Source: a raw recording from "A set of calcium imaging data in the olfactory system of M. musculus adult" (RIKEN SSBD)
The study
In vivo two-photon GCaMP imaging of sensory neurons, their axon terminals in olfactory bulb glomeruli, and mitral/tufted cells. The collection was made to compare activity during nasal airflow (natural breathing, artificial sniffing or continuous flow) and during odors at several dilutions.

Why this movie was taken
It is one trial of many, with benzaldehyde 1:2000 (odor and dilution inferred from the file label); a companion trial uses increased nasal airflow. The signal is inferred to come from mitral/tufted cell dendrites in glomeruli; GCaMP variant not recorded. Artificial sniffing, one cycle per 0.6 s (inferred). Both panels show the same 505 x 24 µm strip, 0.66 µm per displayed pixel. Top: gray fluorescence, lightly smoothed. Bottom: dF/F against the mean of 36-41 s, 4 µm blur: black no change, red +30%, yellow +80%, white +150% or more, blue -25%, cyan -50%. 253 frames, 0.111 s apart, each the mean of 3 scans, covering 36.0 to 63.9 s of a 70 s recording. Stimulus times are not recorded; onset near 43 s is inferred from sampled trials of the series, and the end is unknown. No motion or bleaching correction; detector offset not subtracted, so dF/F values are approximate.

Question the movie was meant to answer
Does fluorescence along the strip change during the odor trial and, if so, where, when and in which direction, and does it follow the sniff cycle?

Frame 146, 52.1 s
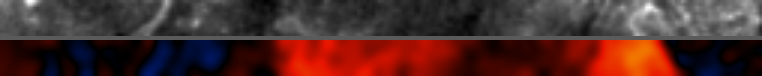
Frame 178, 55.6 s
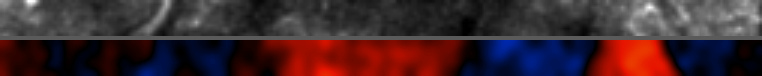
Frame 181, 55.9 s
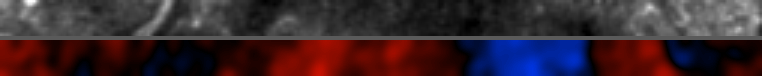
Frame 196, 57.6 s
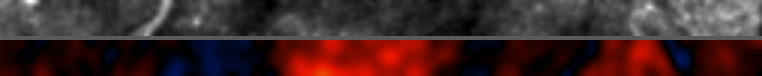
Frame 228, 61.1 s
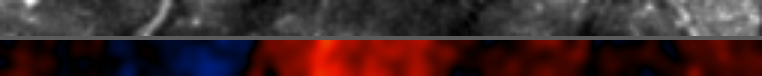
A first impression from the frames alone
Poststimulus undershoot with reduced sniff pulses that recover over seconds. Seen: from 55.6 s the middle tufts fall past their pre-odor troughs, averaging about 19% below their mean at 56.15 s, locally 25%. Small pulses with the 0.6 s period continue, and their amplitude returns over about 2-4 s. Inference: both mean and pulse size drop while the timing survives, so the airflow input seems to be scaled down rather than stopped. Lingering inhibition, presynaptic suppression or adapted sensory input could do this in a glomerulus that responded only weakly to the odor. The companion airflow trial sinks only 4-5% with nearly full pulses (earlier note), so airflow change explains part at most, if the trials are comparable.

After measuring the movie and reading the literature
Airflow-driven glomerulus dims briefly after odor ends
In one trial, when the odor response ended, one smell-processing patch that pulses with each artificial sniff fell about 14% below its resting brightness and its pulses shrank by about 40% without losing the rhythm, and both came back within two to three seconds; the cause was not tested.

The cause could not be tested: there is no blank trial, no airflow trace, no repeated odor trial and no axon-terminal recording of this glomerulus. What follows is one domain in one odor trial.

Before the odor, the middle domain brightens and dims with each artificial sniff. At about 55.6 s, when the odor-driven domains switch off, it falls below anything seen before. The lowest frame is -19% at 56.15 s, as the reader said, but over whole sniff cycles the fall is 13.5-15%. Pulses shrink from 0.166 to about 0.10 dF/F and are back in their pre-odor range by about 57.5 s; the mean recovers by 58.7-59.0 s. Phase stays within a few degrees of its pre-odor value. Such values occur in 0 of 33 other windows of this trial and 0 of 33 matching windows of the airflow trial. A simulated constant pulse, carried through the same dip and the same three-scan averaging, comes back at 0.158, so processing does not make the loss. Registration, clipping and duplicate checks show no artefact.

The airflow trial slides to about -6% and stays there, with pulses 10-24% smaller. Two of 25 bins there, one of them in this domain, also lose both mean and pulse. Some of the effect therefore follows a stimulus end without odor.

The dip is not private to the middle domain. At 56.7 s, pulses are below their pre-odor range in 8 of 25 bins and above it in one. Three of six regions rebound: the large odor domain, the middle and, more weakly, the tuft, with half-rebounds at 57.37-57.59 s. Something shared acts for about two seconds: inhibition or reduced sensory output after odor, or a short fall in nasal flow as a valve closes. Rising pulses at the right end and the absence of a rebound in the left airflow patch speak against plain flow loss without settling it. I put a neural OFF effect at 0.5 and a flow transient at 0.38.

That the input is scaled down is inference. Pulse follows mean over the trial (r = 0.92), yet the dip's pulse is smaller than that relation predicts (0.098 against 0.128), and indicator nonlinearity or postsynaptic inhibition could give a similar relation. The reader's claim that airflow explains part at most is not secured.

Post-odor suppression of mitral/tufted glomeruli is already in print (PMC13066794). What is left is the pulse-size detail, and the probable source paper could not be read.

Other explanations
1) Brief fall in nasal airflow or pressure when the odor line closes: about 0.38. For: pulses below range in 8 of 25 bins; three domains rebound within 0.22 s; pulses also fall after the airflow trial's end (118 and 336 µm bins; left patch); restored flow with residual odor would explain the large domain's rebound. Against: right-end pulses rise; phase unchanged; no 2 s dip with rebound in the airflow trial; no rebound in the left airflow-sensitive patch (+0.007). Not excluded, because valve sequences may differ.
2) Sensory-neuron after-suppression or presynaptic inhibition: part of the 0.5 above. For: mean and pulse covary. Against: weak odor response (+0.06), and an onset (+0.19) resembling the airflow trial's (+0.15). Terminals not imaged here.
3) GCaMP nonlinearity as the reason for the smaller pulses: compatible with the pulse-mean relation and the most direct threat to 'input is scaled'; it does not explain the fall in mean, so it adds to 1 or 2.
4) Motion, focus, clipping, sampling, scattered light: about 0.05. Against: checks and the constant-pulse simulation; loss of neighbour glow cannot take the signal below its pre-odor level.
The rest, about 0.07, is unknown.

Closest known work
NEAREST OPENED: PMC13066794, mitral/tufted dendrite GCaMP6f in mouse glomeruli. Same: post-odor OFF responses, including suppression of glomeruli after offset; release of odor-evoked inhibition or cortical feedback proposed. Differs: the passages read use population vectors and do not measure sniff-locked pulse size during suppression. LEFT AS NEW: only that pulse size falls with the mean and recovers while phase is kept, in one domain of one trial.
PMC8059884 (opened): suppressive mitral/tufted calcium responses nearly always accompany reduced glutamate input. Differs: responses during odor.
PMC7378796 (opened): sniff-locking without odor; no post-odor test in the passages read.
PMC13116878 (opened): basal glomerular activity falls with a plugged nostril; supports the airflow rival.
PMC5719977, PMC4672005 (opened): adaptation and history effects; no matching trace in the passages read.
PMC7335155 (opened): odor antagonism in sensory neurons; no post-odor dip in the passages read.
PMC3761593 ('odor afterimage', title seen): could not be opened.
PMC3027679 (abstract only): nasal flow rate reshapes bulbar responses in rat.

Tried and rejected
Gray traces with gamma removed gave about -0.24 as the cycle mean, inflated by the display black level; decoded dF/F used instead. A detrended fit at 55.8 s gave a pulse of 0.079 but spans the step down, so it was not used. Slow phase drift in a check came largely from the assumed 0.600 s period; 0.6005 s used later. Rejected: the dip belongs only to the middle domain; the pulse loss is a sampling or step artefact. Narrowed: my first statement that pulses shrink across the airflow-driven patches; the left patch's fall (0.084 to 0.050) is at the edge of its pre-odor minimum (0.056) and also happens in the airflow trial (0.078 to 0.039). Weakened, not excluded: simple loss of sniff drive. Search 28 did not return a closer paper on selective glomerular inhibition.

